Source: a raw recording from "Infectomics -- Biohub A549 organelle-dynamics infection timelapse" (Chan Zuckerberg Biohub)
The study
Live A549 human lung adenocarcinoma cells carrying fluorescent reporters were imaged in 3D over time on Mantis, a combined label-free and light-sheet microscope, under three conditions: uninfected, dengue virus (MOI 5) and Zika virus (MOI 5), with 81 fields each.

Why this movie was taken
It is one field of the dengue well (B3) in a systematic collection, not chosen for what it shows. Left panel: fluorescence, green = CAAX-mScarlet (plasma membrane), magenta = H2B-IFP (nucleus). Right panel: label-free phase of the same field, one plane. There are 11 frames, 120 min apart, from 5 to 25 h after infection, taking the archive's 'hours post perturbation' as the time of the first frame; 0.260 µm per pixel. Fluorescence is a projection that may not span the cells' whole depth, shown with gamma 0.7 and fixed contrast; the brightest parts can saturate. Bleaching, drift and focus are not corrected. No channel reports which cells are infected, and fields of one well may overlap, so they are not independent replicates. Uninfected (B2) and Zika (B4) movies share the layout and timing.

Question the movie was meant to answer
How do the shape, membrane, nuclei and number of cells in a dengue-exposed well behave over this period, and does this differ from uninfected cells?

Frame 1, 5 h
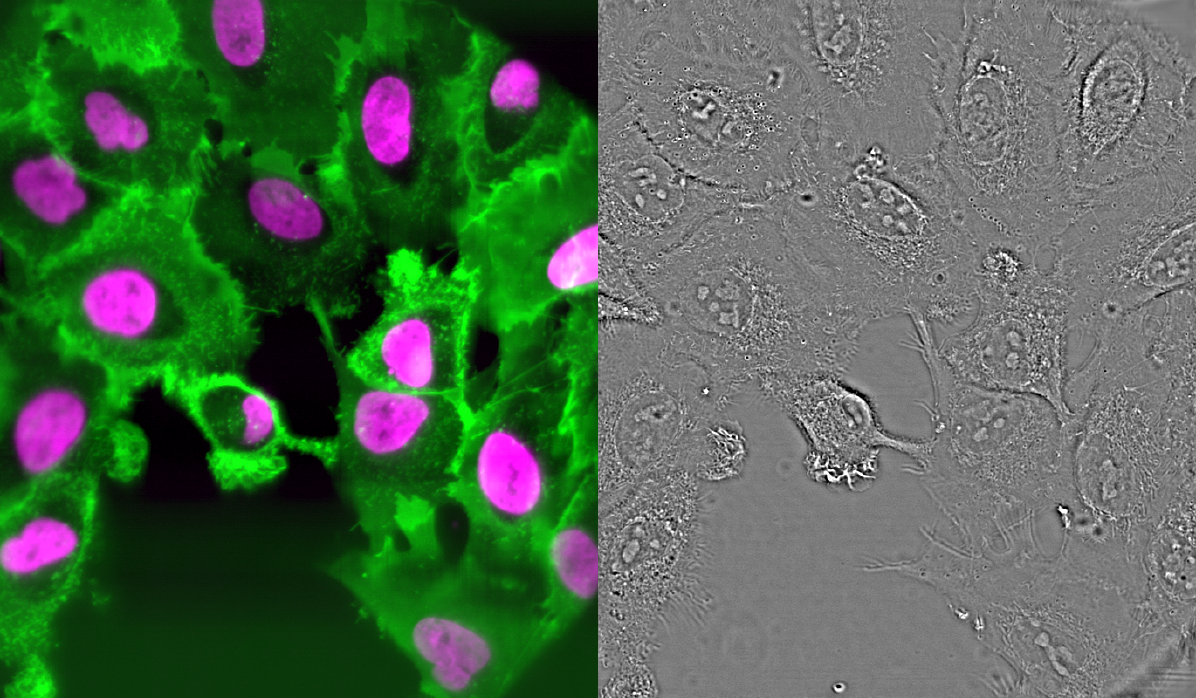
These A549 cells, lung adenocarcinoma cells that grow as a flat epithelial sheet, are exposed to dengue virus. CAAX-mScarlet, held by its lipid tail in the inner leaflet of the plasma membrane, brightens wherever membrane folds or stacks. H2B-IFP reports chromatin, so it would show mitotic condensation or death-related shrinkage. Dengue is known to enter by endocytosis and copy its RNA on remodelled ER, with new virions usually released from around half a day onward. At 5 h, infected cells are probably translating and beginning replication, so little visible damage is expected. The movie tests whether spreading, division and survival later change, though it cannot say which cells are infected.

The sheet looks healthy: about 16 nuclei are smooth or gently lobed, most with intact nucleoli in phase, and none is fragmented or at metaphase. Two cells at the upper edge differ: their nucleoli have broken up into a coarse texture in phase, and one is already thicker, so they may be in late G2 or prophase. Most cells are well spread and meet neighbours along membrane-rich contacts, and edges facing the open gap carry fine retraction fibres or filopodia. Two closely apposed cells may be recent sisters. The exception is a compact cell in the gap, with a ruffled lobe, a strand reaching its neighbour, and a crescent nucleus pressed aside by a dim, rounded region, possibly a large vacuole or simply thick cytoplasm. It could be migrating or stressed; one frame cannot link this to virus.

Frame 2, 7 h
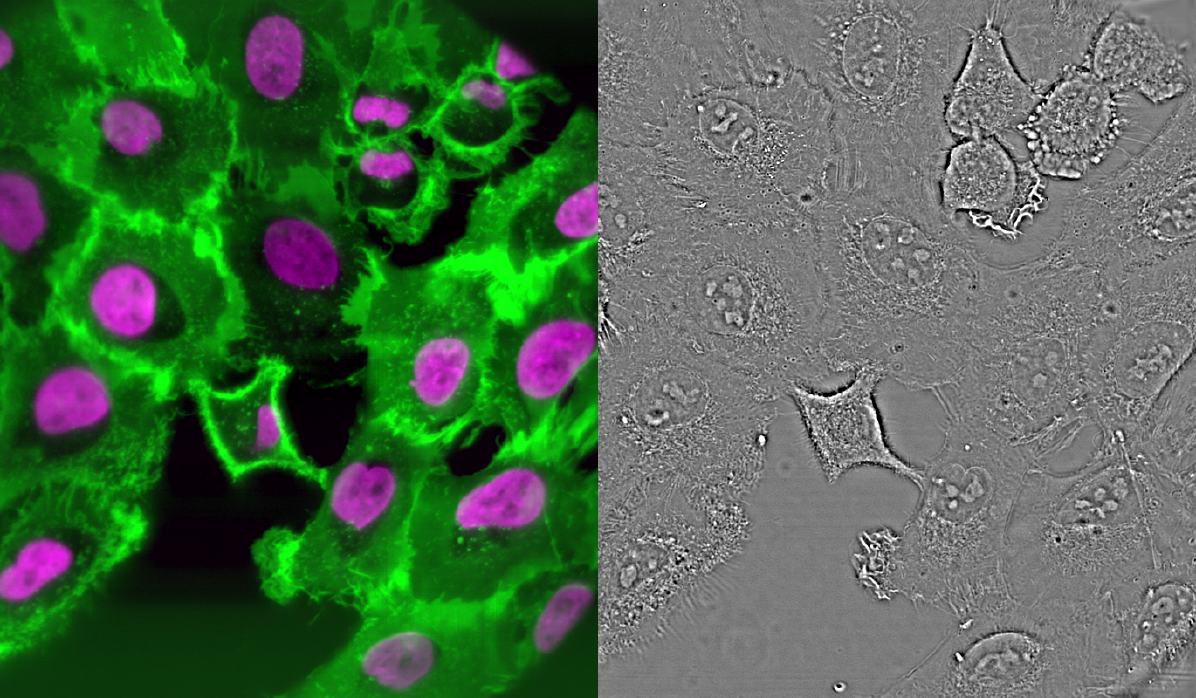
Two cells have probably divided at the upper edge of the sheet, so dengue exposure has not stopped mitosis here by 7 h. Where two spread interphase cells lay, phase now shows four compact ones. One pair has dense, bar-shaped H2B masses lying parallel in separate cell bodies, as in telophase; the other has small nuclei and is less certain, partly out of view. Their blebbed, ruffled margins fit daughters re-spreading with spare membrane, and their rounding has left a gap beside them.

The two apposed cells have moved apart and flattened, one recognisable by the same small nuclear bud. This fits recent sisters spreading, though not proof; the lower one now ruffles into the open gap.

The gap cell has lost its ruffled lobe and is pulled into a star, its concave edges suggesting contractile tension between anchor points. Its granular interior in phase weakens my vacuole idea, although the nucleus remains pressed aside. No cell here is clearly dying.

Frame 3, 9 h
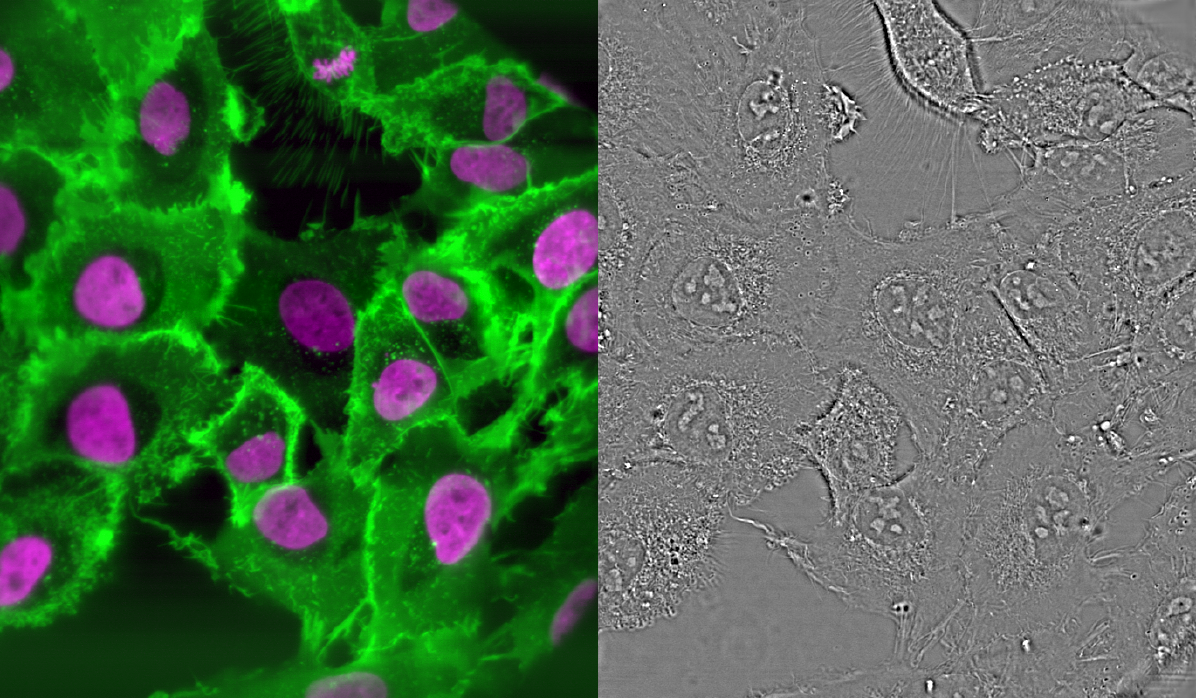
Another cell has entered mitosis: near the upper edge, H2B is condensed into a ragged plate, as in prometaphase or early metaphase. Its body has thickened in phase, and long parallel retraction fibres cross the newly bared gap, marking where it was spread. It is probably the large-nucleus cell seen there at 7 h. The earlier compact, blebbed daughters are gone. Flatter cells with smooth interphase nuclei now occupy that region, consistent with mitotic exit and re-spreading, though I cannot match every daughter. Two of these nuclei, at the upper right, are still joined by a very thin H2B thread. They are probably the less certain pair of 7 h, so a strand of chromatin seems to have been caught between sisters as they separated.

The gap cell is recovering: its nucleus is now fuller and oval, and its body is broader and joined to its neighbours. This fits temporary squeezing or contraction and argues against dying. The neighbour that was ruffling has advanced, bringing its nucleus up against this cell and sending a thin lamella into the open space. Together they have closed much of the central gap.

Division and migration therefore continue at 9 h with no clear cell death, though infected cells could still look normal.

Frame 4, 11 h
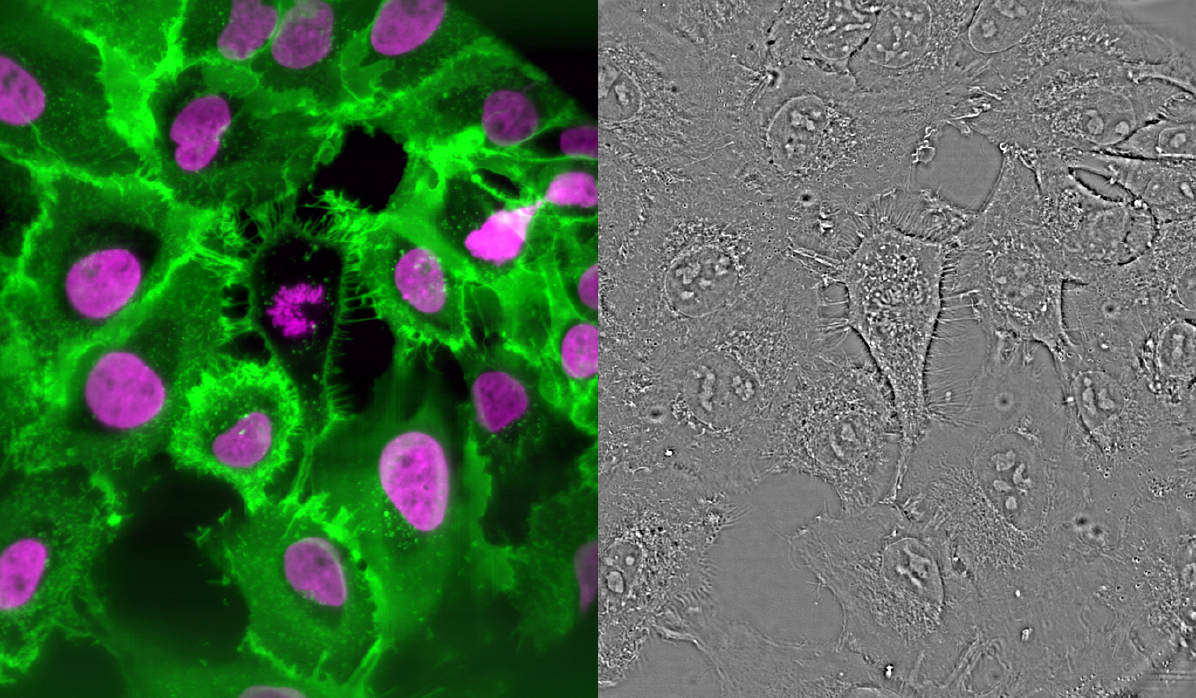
The dim central cell has entered mitosis since 9 h, so cells in this dengue-exposed well are still starting division at 11 h. Its H2B is now a ragged rosette with a clear centre, open on one side, as in prometaphase with the spindle seen near end-on. Its nucleoli and smooth nuclear outline are gone in phase. The cell has drawn in its margins but not fully rounded, and dense retraction fibres still tether it to its neighbours across newly bared gaps. Its dim interior at both times mainly reflects low CAAX-mScarlet.

The upper mitotic cell has probably divided: two close interphase nuclei now lie near its old position, and cells have covered most of the adjoining gap.

A third division has probably ended badly at the upper right. Two strikingly H2B-bright nuclei, their centres about 20 µm apart, now lie where a single bright nucleus was at 9 h, and they taper toward each other and touch at a bright point. A chromatin bridge between sisters that failed to separate their DNA fits this best, though the mitosis itself fell between frames. The other pair's fine H2B thread also persists: an overlapping field of the well shows it spanning about 34 µm between the nuclei.

The recovering gap cell has rounded its outline, with a membrane-rich fringe all around, while its neighbour has moved away and the gap between them has widened.

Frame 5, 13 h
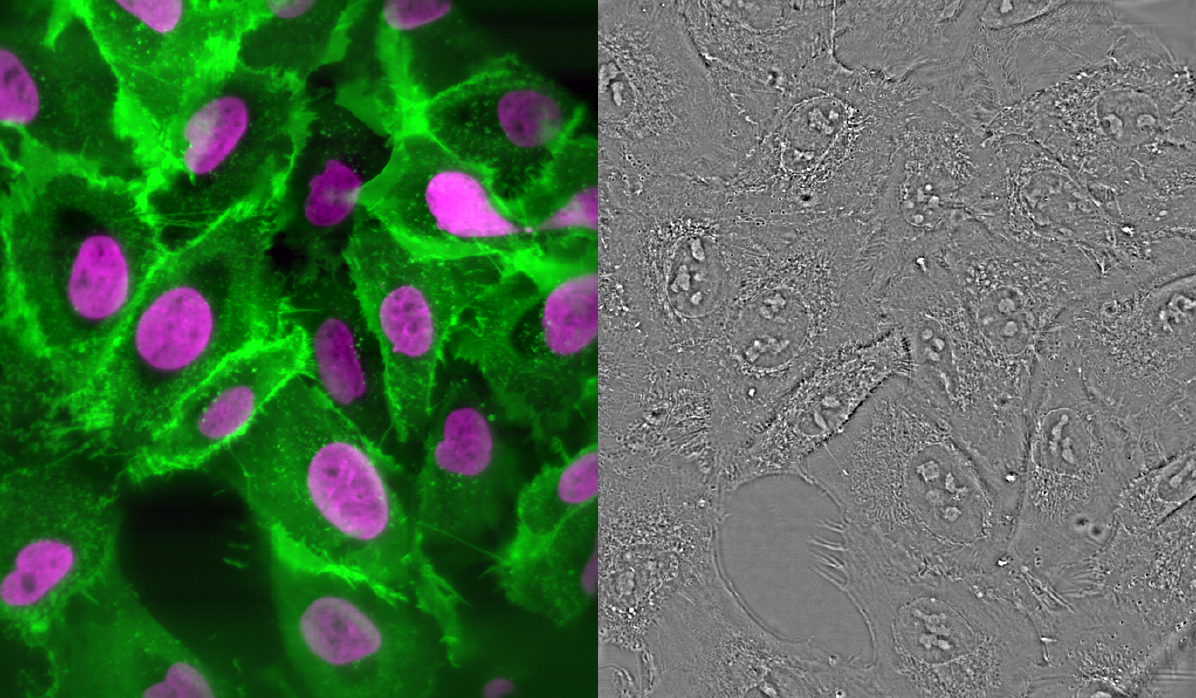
The central cell has almost certainly completed division: two nuclei with dim H2B now lie along its former long axis, in cells with the same unusually low CAAX-mScarlet. Both have smooth interphase chromatin and nucleoli visible again in phase, so exit from mitosis took under two hours. The daughters have flattened and neighbours have moved in, closing most of the gaps once crossed by retraction fibres.

The two H2B-bright sisters are moving apart while still joined. Their centres are now about 34 µm apart, up from 20, and each nucleus is drawn into a teardrop whose point meets the other's at a small H2B knot. Phase shows nucleoli in flat cells, so both are in interphase and under tension rather than dying. This strengthens the reading of a chromatin bridge from missegregated DNA. In other human cells such bridges are known to put joined nuclei under mechanical tension and to delay abscission (PMC12528419, PMC8699595). Such errors also occur in uninfected cancer cells.

The former gap cell has lost its fringe and elongated into a spindle, so its shape keeps changing without collapse. No cell is clearly dying at 13 h.

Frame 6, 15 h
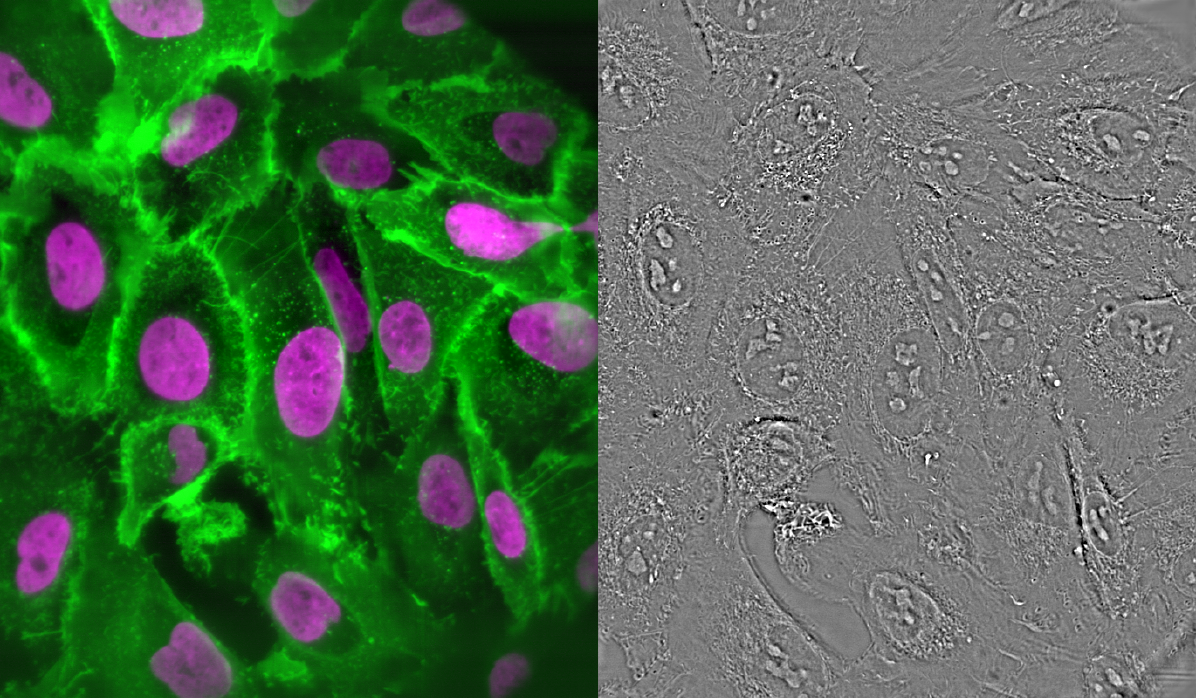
The sheet is rearranging mainly by migration: I see no mitotic figure and no clear death at 15 h. The former gap cell has pulled in its spindle ends and shifted to the edge of the remaining gap, pushing a heavily folded, ruffling lobe into it. Its nucleus is again a crescent pressed aside, as at 5 h. This return after a full recovery suggests a repeating cycle of contraction and protrusion in a motile cell rather than progressive injury, though stress or infection cannot be excluded.

The large-nucleus cell has moved into the space it vacated, probably squeezing the lower low-CAAX daughter, whose nucleus is now a narrow rod alongside. Its sister's nucleus, farther away, is a relaxed oval. A slender cell, probably from the right edge, has wedged in below.

The H2B-bright nucleus still tapers toward its neighbour, now mostly out of view, so a persistent chromatin bridge remains plausible.

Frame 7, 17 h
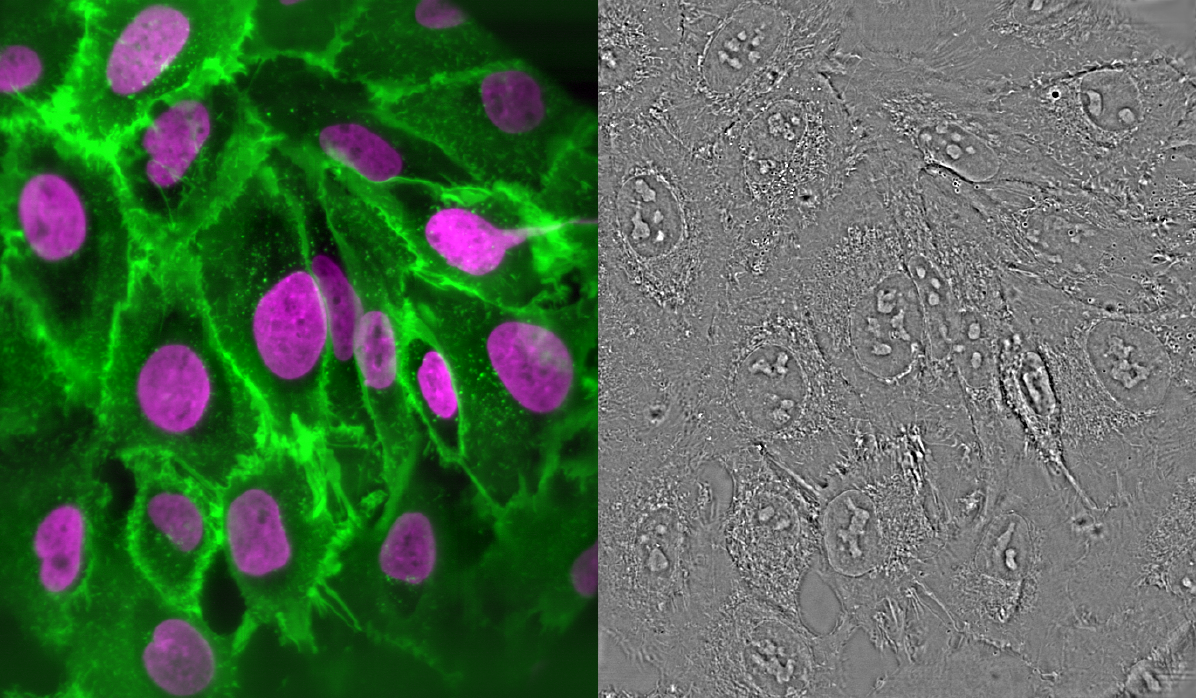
The sheet is still healing itself by migration at 17 h. The cell below the gap has crawled up beside the former gap cell, with a folded, ruffled membrane fan at its front and retraction fibres behind, leaving only a small hole. The former gap cell has withdrawn its ruffling lobe and its nucleus is again a centred oval, a second recovery that favours reversible deformation over progressive injury.

The slender cell has probably squeezed upward between its neighbours: a compact, bright nucleus now sits in a thick body trailing a long, thin tail. Near its path, an oval nucleus has narrowed beside the still rod-shaped low-CAAX daughter, as crowding would produce. Toward the upper left, another nucleus has a new basal lobe, perhaps from compression.

A thin H2B strand now runs from the bright nucleus's point to the field edge, strengthening the chromatin-bridge reading; its partner has probably moved away and stretched it. I see no mitosis or clear death, so any infection here remains visibly silent.

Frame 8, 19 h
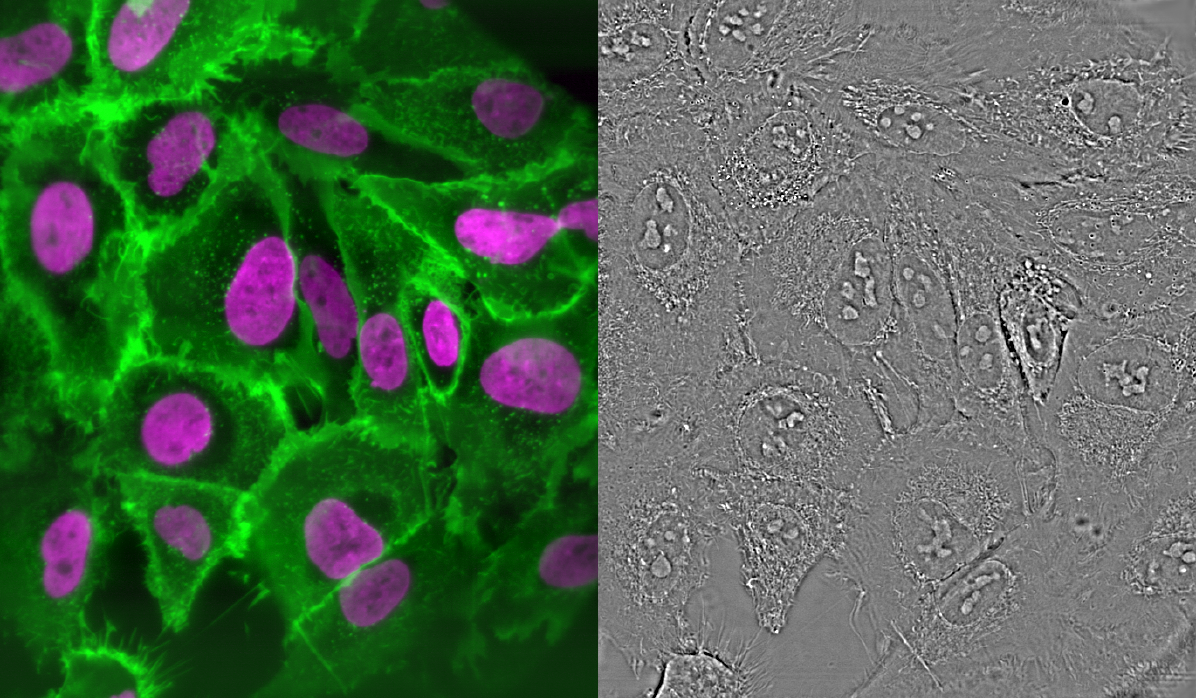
The H2B-bright nucleus is now visibly joined to its equally bright partner, which has come back into view, by a short tapered neck. This makes a chromatin bridge between incompletely separated sisters much more likely. The two nuclei have apparently drawn closer after stretching the link, and both still look interphase.

Crowding has eased elsewhere. As the large-nucleus cell shifted aside, the low-CAAX daughter's rod-shaped nucleus and its narrowed neighbour both widened. The lobed nucleus toward the upper left has smoothed too, so these shapes were probably elastic compression.

The crawling cell has turned its ruffled fan into a broad, flat lamella, and its nucleus now presses against a neighbour's. Behind it, the former gap cell tapers to a point as the lowest cell withdraws, reopening a gap below.

The slender cell has lost its long tail and grown thick and vesicle-rich in phase. Its nucleus is compact but intact, so contraction or early stress are both possible. I see no mitosis or definite death.

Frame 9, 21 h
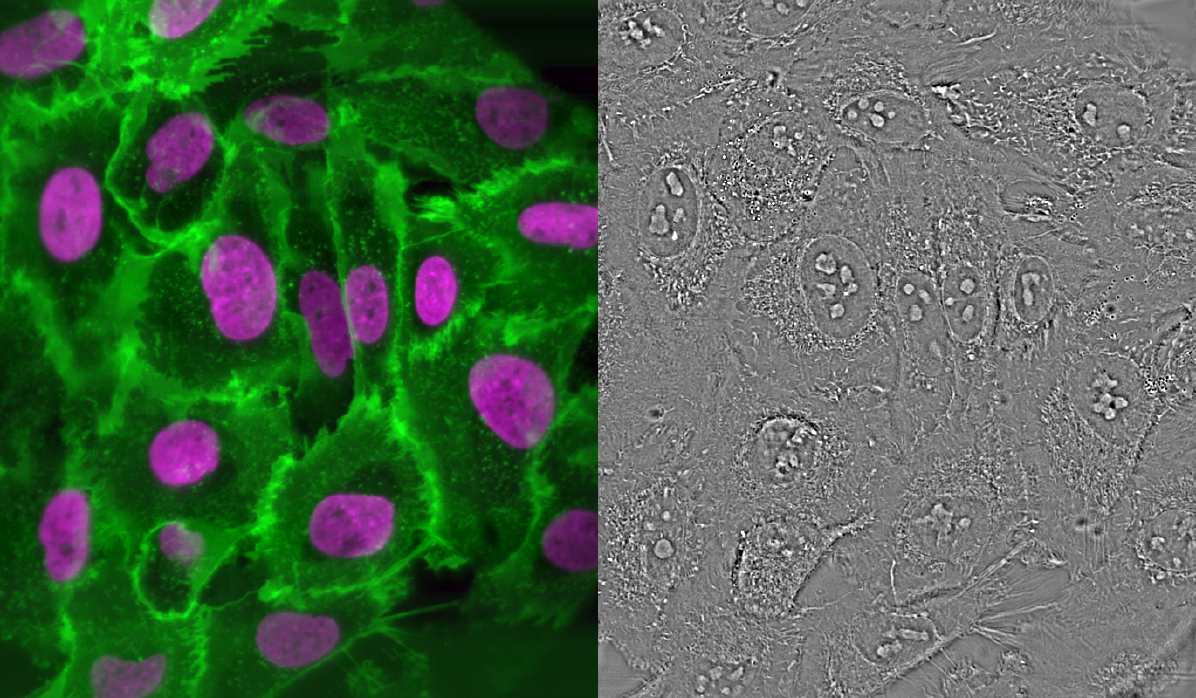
The chromatin-bridge sisters seem to have come back together as one cell with two nuclei. The H2B-bright nucleus has shifted toward the field edge, and an overlapping field of the same well shows its partner pressed against it, their centres about 18 µm apart (25 µm at 19 h), with no membrane between them and one common outline. A trapped bridge that made cytokinesis regress would do this, although close overlap of two cells is not fully excluded. Both nuclei are smooth and look interphase.

The slender cell has recovered, so its compaction at 19 h was a reversible contraction rather than early death. Its nucleus is now wider and smoothly oval, and phase shows a flat cell in place of the thick, vesicle-rich body. Beside it, the low-CAAX daughter and its neighbour lie parallel, and cells have sealed the small hole below them, probably with the daughter's own thin, dim cytoplasm.

The crawling cell's nucleus has rounded as it separated from the neighbour it was pressing. The lowest cell has advanced again, bringing an indented nucleus into view and narrowing the gap.

The former gap cell has contracted once more: it is thick in phase, keeps a strand to its neighbour, and its nucleus is pressed aside by a dim rounded region, as at 5 h. Its earlier recoveries favour another motility cycle, though stress remains possible. I see no mitosis or clear death.

